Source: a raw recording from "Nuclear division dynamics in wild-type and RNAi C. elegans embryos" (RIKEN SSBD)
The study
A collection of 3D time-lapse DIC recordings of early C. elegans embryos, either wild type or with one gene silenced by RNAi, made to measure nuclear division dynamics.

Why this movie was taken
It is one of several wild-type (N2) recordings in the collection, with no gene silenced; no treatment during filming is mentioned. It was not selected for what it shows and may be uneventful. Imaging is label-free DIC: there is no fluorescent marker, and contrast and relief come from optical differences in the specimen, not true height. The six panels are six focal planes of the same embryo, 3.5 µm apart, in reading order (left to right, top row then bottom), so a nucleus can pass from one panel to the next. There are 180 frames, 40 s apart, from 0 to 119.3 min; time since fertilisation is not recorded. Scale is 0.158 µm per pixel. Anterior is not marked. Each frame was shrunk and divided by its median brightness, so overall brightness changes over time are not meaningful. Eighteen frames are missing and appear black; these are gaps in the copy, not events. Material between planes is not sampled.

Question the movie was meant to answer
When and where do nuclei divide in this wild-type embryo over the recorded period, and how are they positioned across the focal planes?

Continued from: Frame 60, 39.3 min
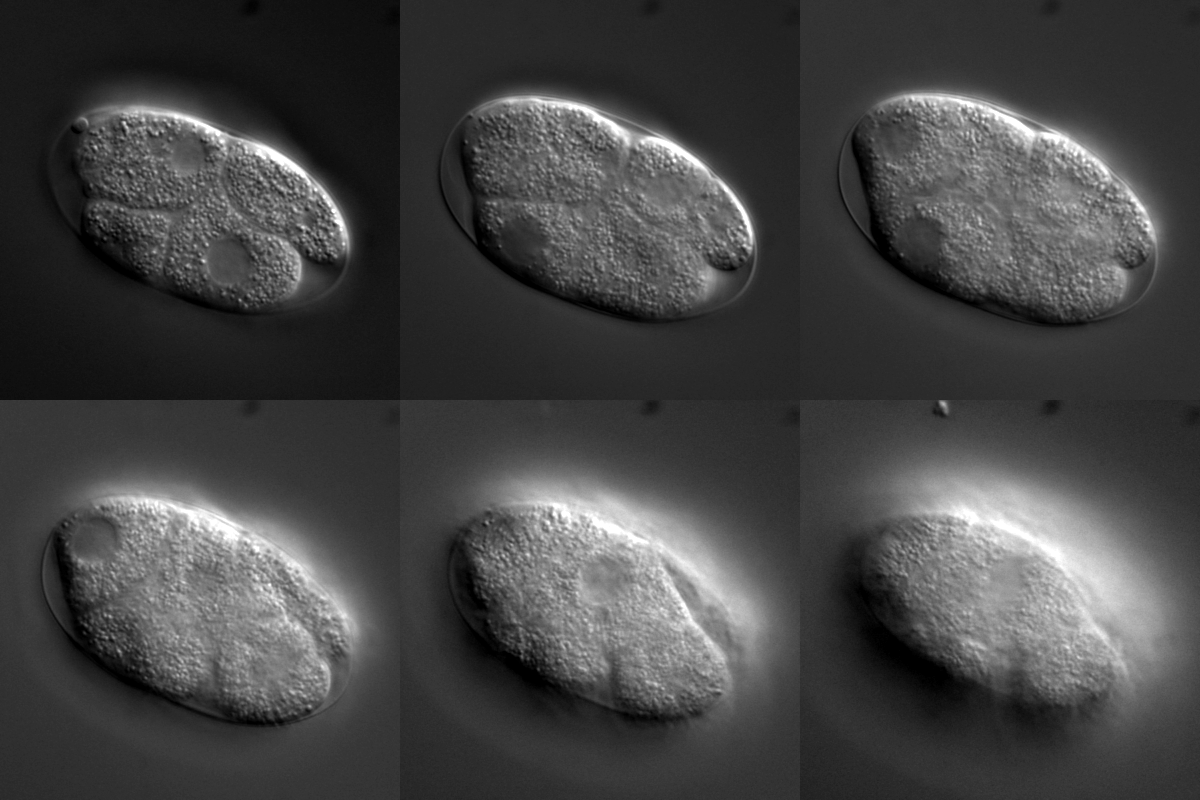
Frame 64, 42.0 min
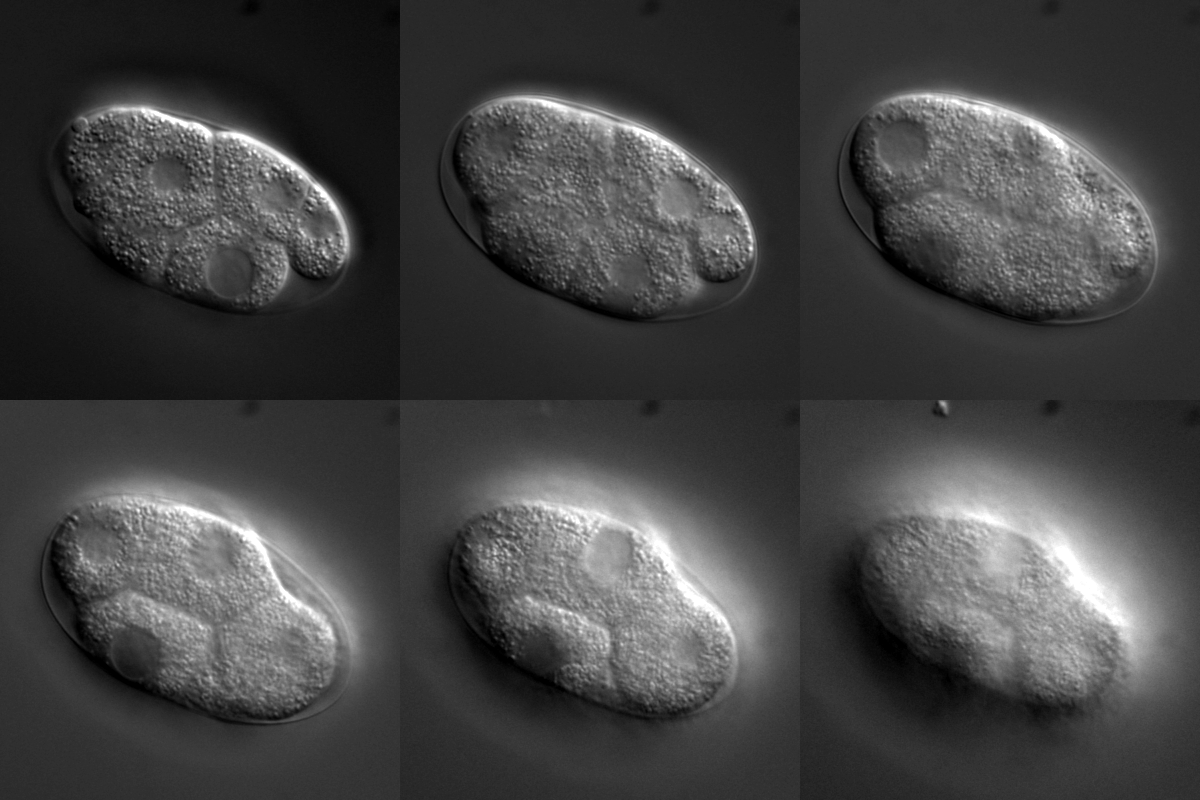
The embryo has reached eight cells: P2 has divided unequally, so the cleft left open at 39.3 min was probably its furrow. The small posterior lobe beside E rounds up and shows its own nucleus by about 40.7 min, in the first two planes. By then a darker nucleus has also appeared in the larger cell below, in the fourth plane. The small lobe is probably P3 and the larger cell C. In other work, this asymmetric division keeps P granules and germline fate in P3, neither of which is visible here.

The roll continues but eases. ABpl's nucleus shifts another 4 µm or so, mostly by 40.7 min, while ABar's keeps sinking to the fourth and fifth planes and ABal's rises to the third. This brings MS and E toward the first-plane side, so that side is becoming ventral.

E's nucleus sharpens and enlarges beside MS's. The four AB nuclei retain distinct granule-free areas, so no AB granddaughter has visibly entered mitosis.

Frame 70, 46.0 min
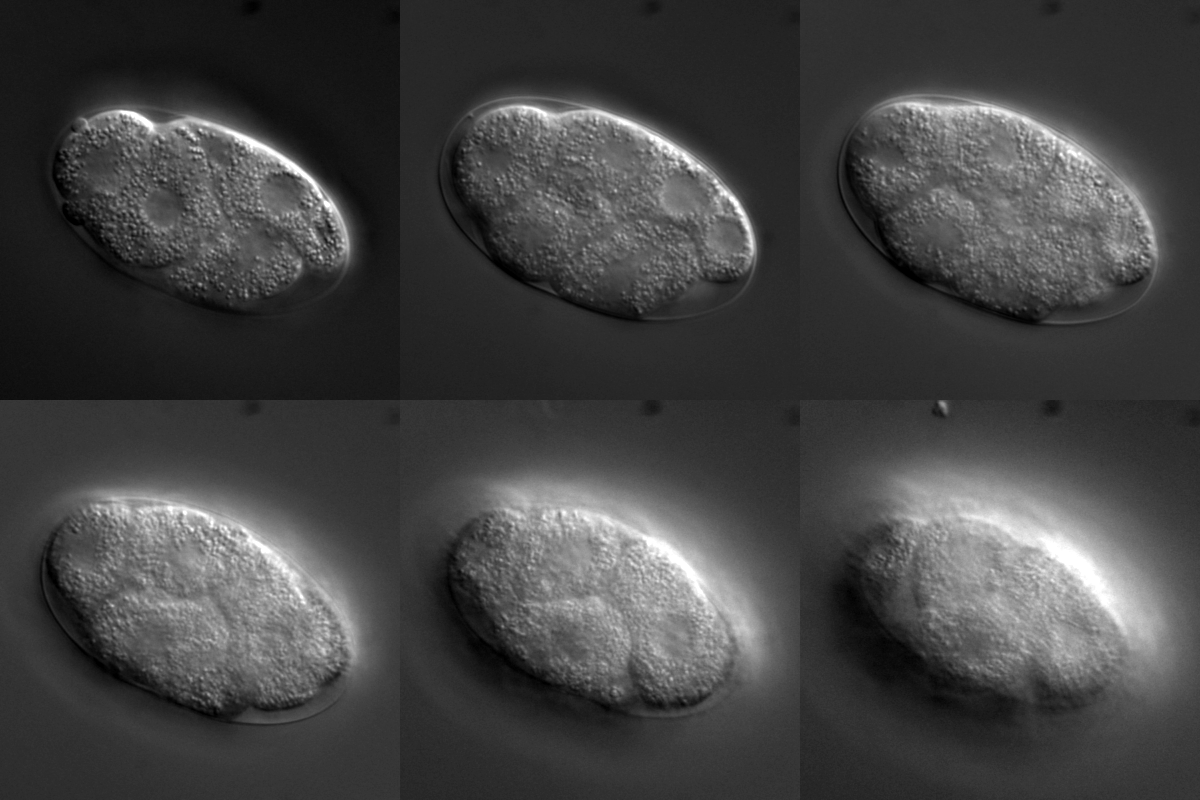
All four AB granddaughters have entered mitosis nearly together, while MS, E, C and P3 remain in interphase. ABpr's nucleus, near the first plane, and the deep ABpl and ABar nuclei are still discs at 43.3 min, blur by 44.7 min and then become broad or elongated granule-poor regions, indicating envelope breakdown and probably spindle assembly. ABal lags slightly, with a shrinking nuclear patch still visible at 46.0 min. MS, E and P3 keep outlined nuclei in the first two planes, and C keeps one in the fifth, supporting the lineage assignments. In other work, AB descendants cycle faster than these P1 descendants.

The roll continues: MS's nucleus moves about 5 µm toward ABpr's side, mostly after 43.3 min, ABpr's sinks toward the second plane, and ABal rises toward the first.

A notch opens beside ABal, and the cleft between C and its AB neighbour sharpens. Mitotic rounding probably exposes these contacts; no new cleavage is established, so the embryo remains at eight cells.

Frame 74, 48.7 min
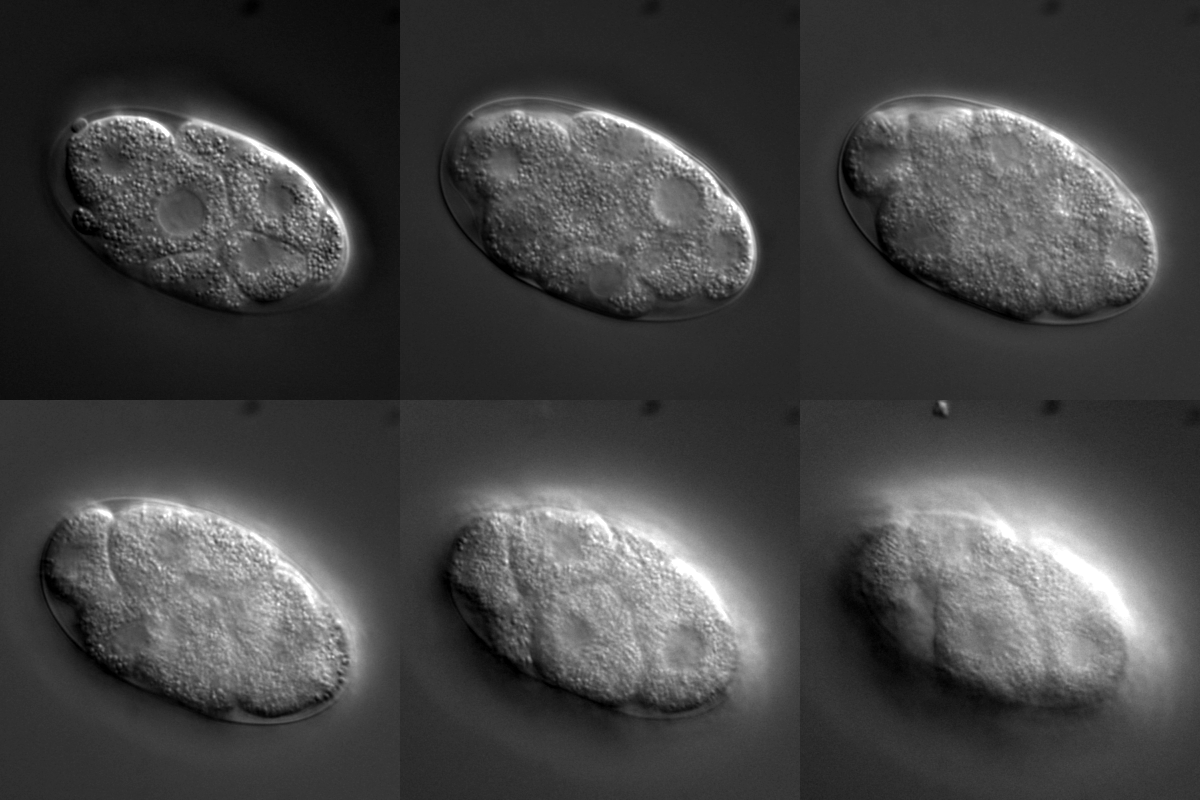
The embryo has probably reached twelve cells: the four AB granddaughters have finished dividing nearly together, while MS, E, C and P3 remain in interphase. At 46.7 min new furrows are already entering; by 47.3 min clefts cross the deeper planes, and smooth nuclei are re-forming on either side. ABpr splits along its flank: one daughter's nucleus rounds up in the second plane and its posterior sister's in the first, with a sharp cleft beside E. Other new nuclei appear anteriorly in the first four planes and deeper beside C, though these planes do not securely pair every sister.

MS's nucleus shifts about 3 µm posteriorly and P3's sinks from the second plane to the third, as ABpr's posterior daughter spreads toward the posterior shell. Spindle elongation within the fixed shell probably pushes these neighbours aside, adding to any remaining roll. E and C keep clear nuclei, so the AB lineage's lead has widened: its cells start another cycle before any of these four visibly enters mitosis.

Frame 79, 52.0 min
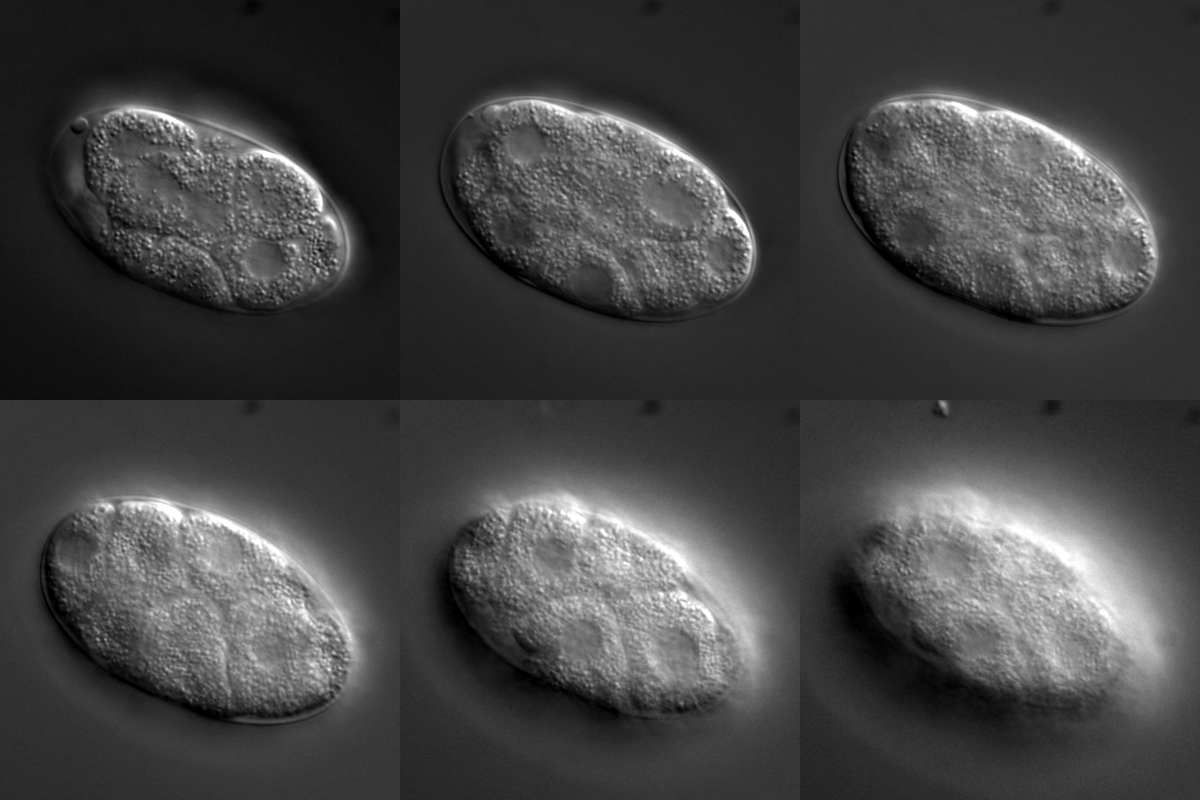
MS has entered mitosis, the first visible entry among the four non-AB cells. Its nucleus is a sharp disc at 48.7 min, softens and becomes oval by about 50.0–50.7 min, and by 52.0 min is an elongated granule-poor band roughly along the embryo's long axis. The envelope has therefore broken down and a spindle has probably formed, though no furrow cuts MS yet. E still has a nuclear area in the second plane, but its edge is fading, suggesting prophase just behind MS. P3 and C retain nuclear areas, consistent with the later cycles known for these lineages.

The AB daughters are in interphase, their nuclei growing into clear discs, as in ABpr's posterior daughter beside E. The cells also shift: near the first plane, the anterior cells withdraw from the shell around the polar body, while the deep anterior cleft becomes shallower. Spreading of AB contacts after cytokinesis and MS rounding probably contribute. The embryo remains at about twelve cells.

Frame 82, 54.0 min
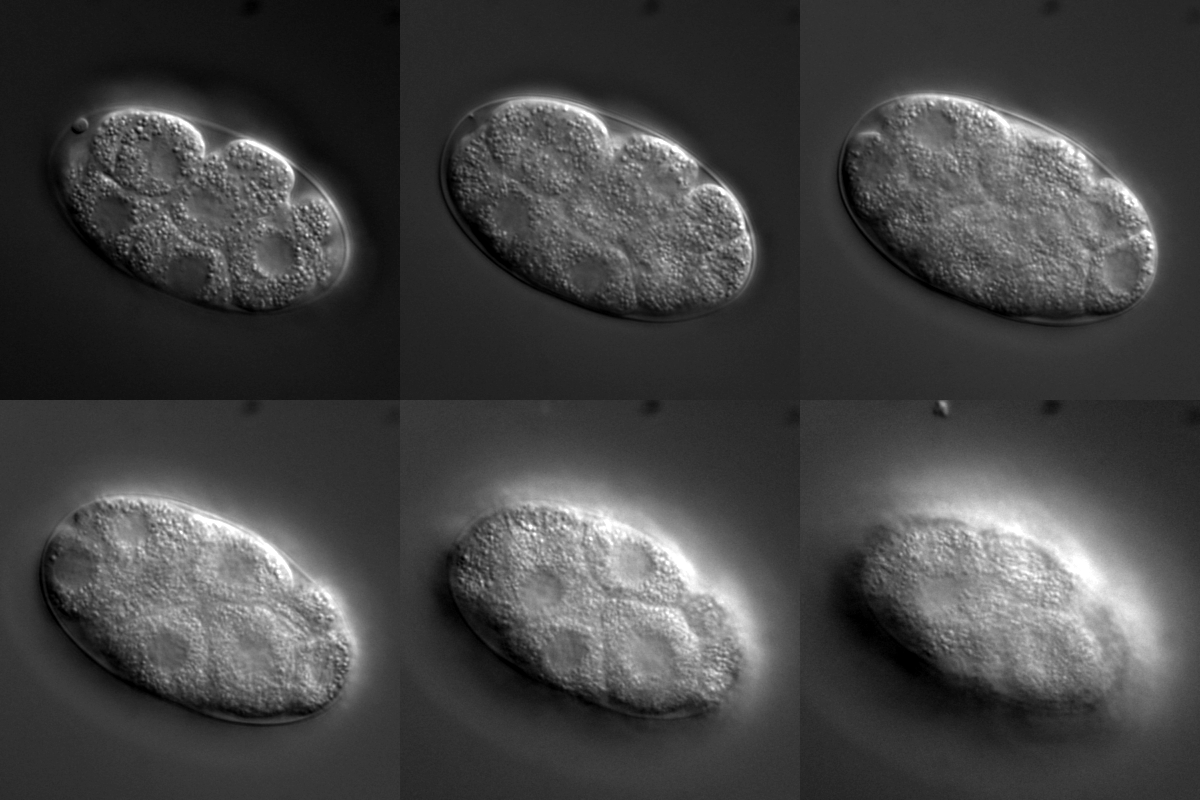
MS has divided and E is following, taking the embryo from thirteen toward fourteen cells. By 53.3 min MS's single elongated spindle region has given way to two rounded granule-poor areas, so these are probably nuclei re-forming in MSa and MSp. E lags slightly: its nuclear disc has been lost to an indistinct patch in the second plane, and a notch opening by 54.0 min sets off a posterior lobe beside P3 that already has a pale area of its own in the third plane, so the notch is probably E's furrow. P3's sharp nucleus in the third plane and C's in the fifth show both still in interphase.

The embryo also rolls in the opposite direction to its earlier turn. ABpr-side nuclei rise to the first plane, an anterior nucleus on the opposite flank sinks from the second to the third and fourth, and a deep AB nucleus moves about 5 µm toward the ABpr side, mostly by 53.3 min. MS elongation against the shell and newly rounding cells probably shift the packing.

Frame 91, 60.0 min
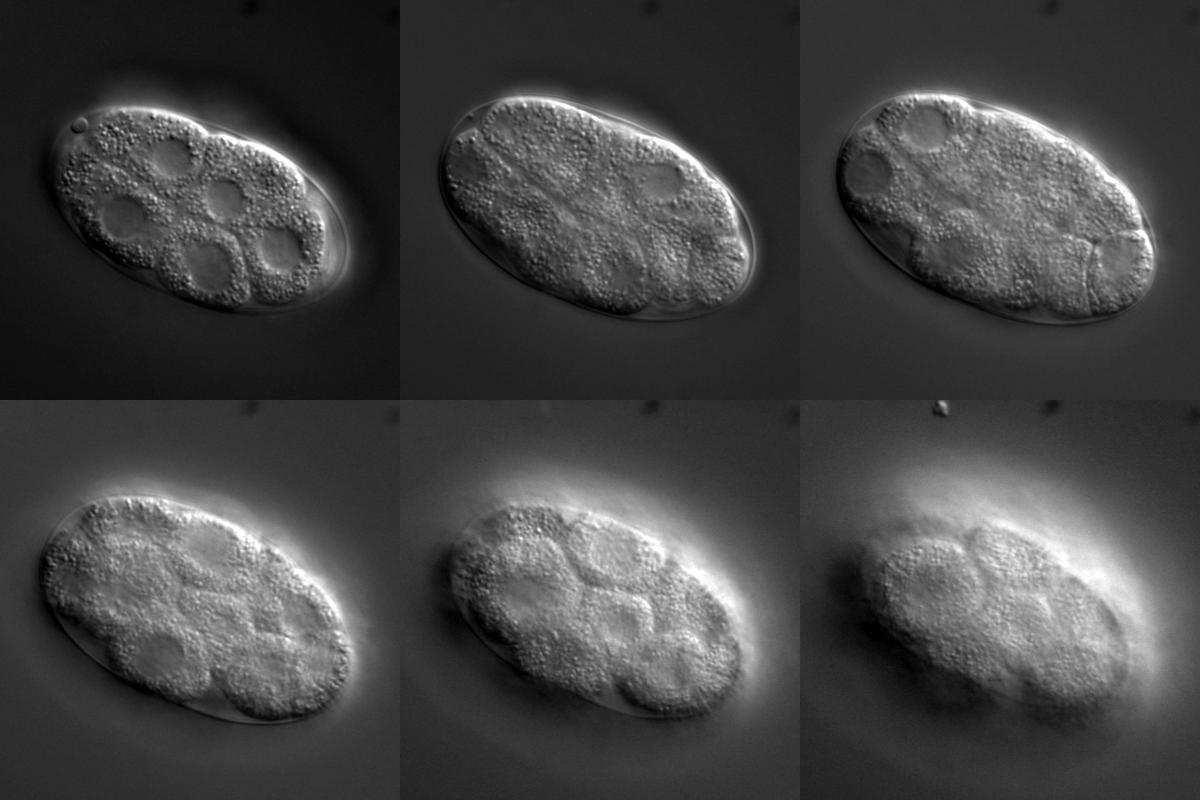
C has divided, following MS and E, bringing the embryo to fifteen cells. At 54.0 min C has one broad nucleus in the fifth plane. By 56.0–56.7 min that outline has given way to an oblique, elongated granule-poor spindle region, and at 57.3–58.0 min a cleft separates a rounded posterior cell; by 60.0 min both this cell and a smaller one anterior to it have nuclei, so these are probably Ca and Cp. E has finished dividing too: from about 55 min one nucleus sharpens in the second plane, probably Ea's, and another, probably Ep's, in the lobe above P3 in the third and then fourth planes.

The paired nuclei near the first plane, probably MSa and MSp, are now distinct discs, confirming mitotic exit. Deep notches between these cells flatten by 57.3 min as mitotic rounding relaxes and contacts probably spread, while a gap opens at the posterior shell.

P3 retains a clear nucleus and remains undivided, matching its known late cycle. The AB nuclei also stay outlined, with two anterior ones rising from the fourth to the third plane, so the next AB round has not visibly begun.

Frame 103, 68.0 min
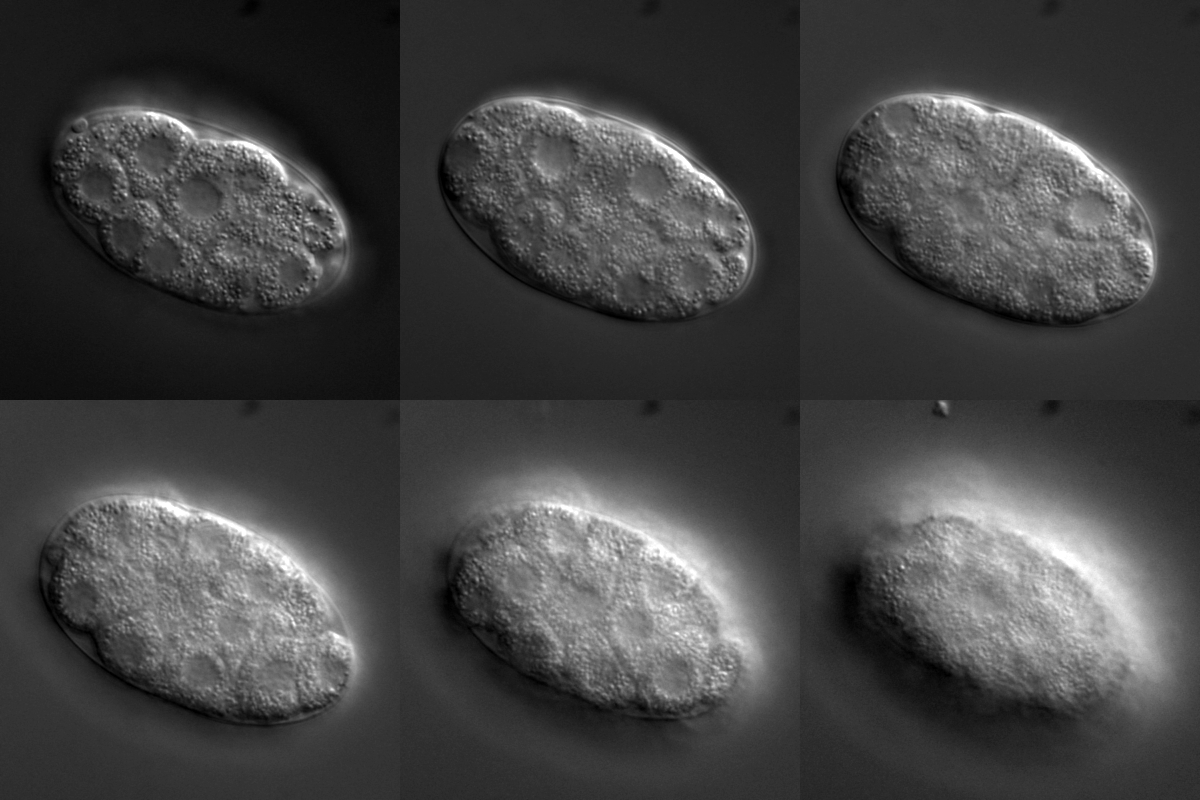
The AB lineage has run through another nearly synchronous division, and P3 has divided with it, taking the embryo to about 24 cells if all eight AB cells completed it. At 61.3 min the deep anterior AB nucleus is losing its outline, and by 62.6 min most AB nuclei, including those on the ABpr side, are blurred or elongated granule-poor regions, so envelopes have broken down. By 64.0 min new clefts separate rounded deep anterior cells; by 66.6–68.0 min smaller nuclei have re-formed. The embryo does not grow, so each round yields smaller cells.

P3's sharp nucleus in the third plane is lost by 62.6 min, and by 63.3–64.6 min a cleft separates two small cells with re-forming nuclei: one beside the E daughters in the second plane, and a posterior lobe whose nucleus lies in the fourth by 68.0 min. In other work, P3 yields the germline cell P4 and the muscle precursor D; the cell beside the gut precursors is probably P4.

MSa and MSp keep sharp, enlarging nuclei near the first plane throughout, and the C daughters keep theirs in the fifth, supporting their slower, lineage-specific clocks. Ea's and Ep's nuclei stay clear in the second and third planes.

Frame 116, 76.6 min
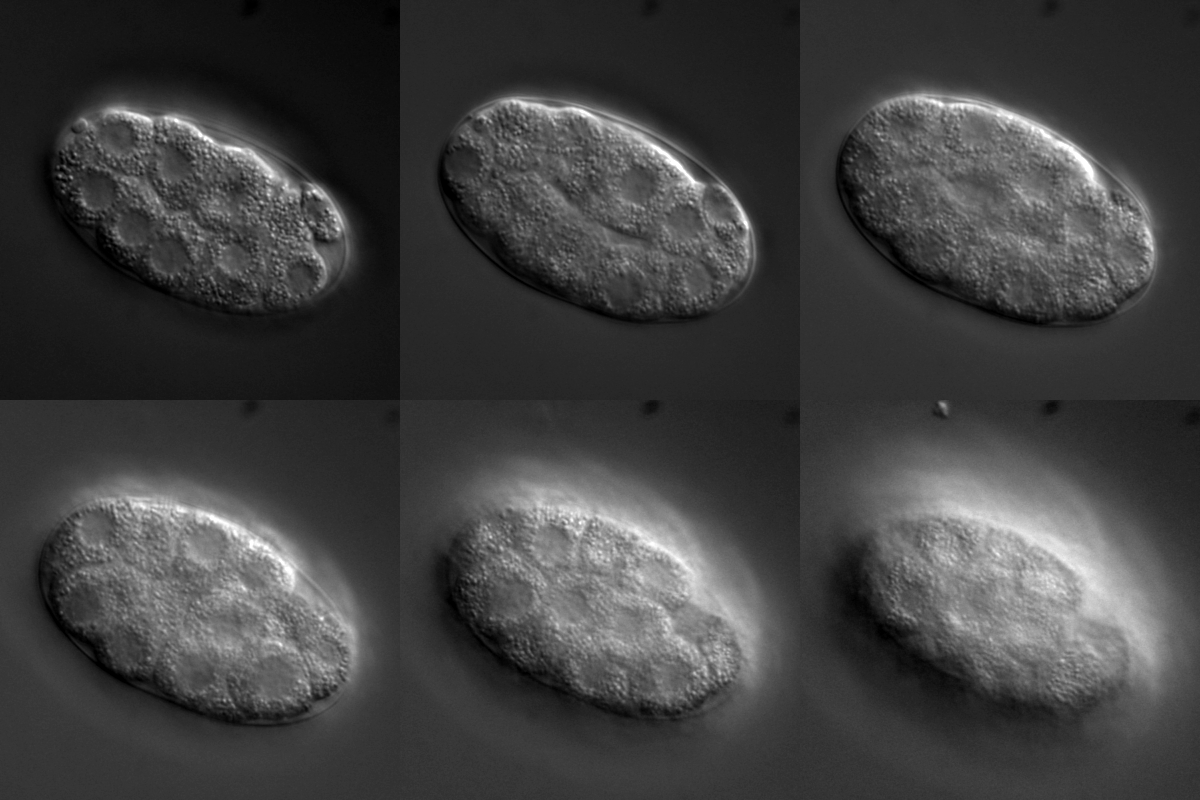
MSa and MSp have probably divided, putting the embryo at about 26 cells if the AB round was complete. Their large nuclei near the first plane lose their discs between about 70.6 and 72.0 min, becoming elongated granule-poor regions. By 74.0 min clefts notch the nearby surface, and smaller nuclei are distinct there by 76.6 min, although each sister cannot be followed securely. The AB cells stay in interphase, their nuclei enlarging into sharp discs along ABpr's side, so lineage timing still differs.

The two daughters of P3 are in interphase too. The smaller cell beside the E daughters, probably P4, shows a large clear nucleus in the second plane from about 70.6 min, and its posterior sister, probably D, keeps one in the fourth.

The nuclei of Ea and Ep now lie side by side in the second plane. In other work, gastrulation begins at the 26-cell stage, when these gut precursors internalise by apical actomyosin contraction (PMC3583717), but their internalisation is not established here. A deep posterior notch shows the packing changing.

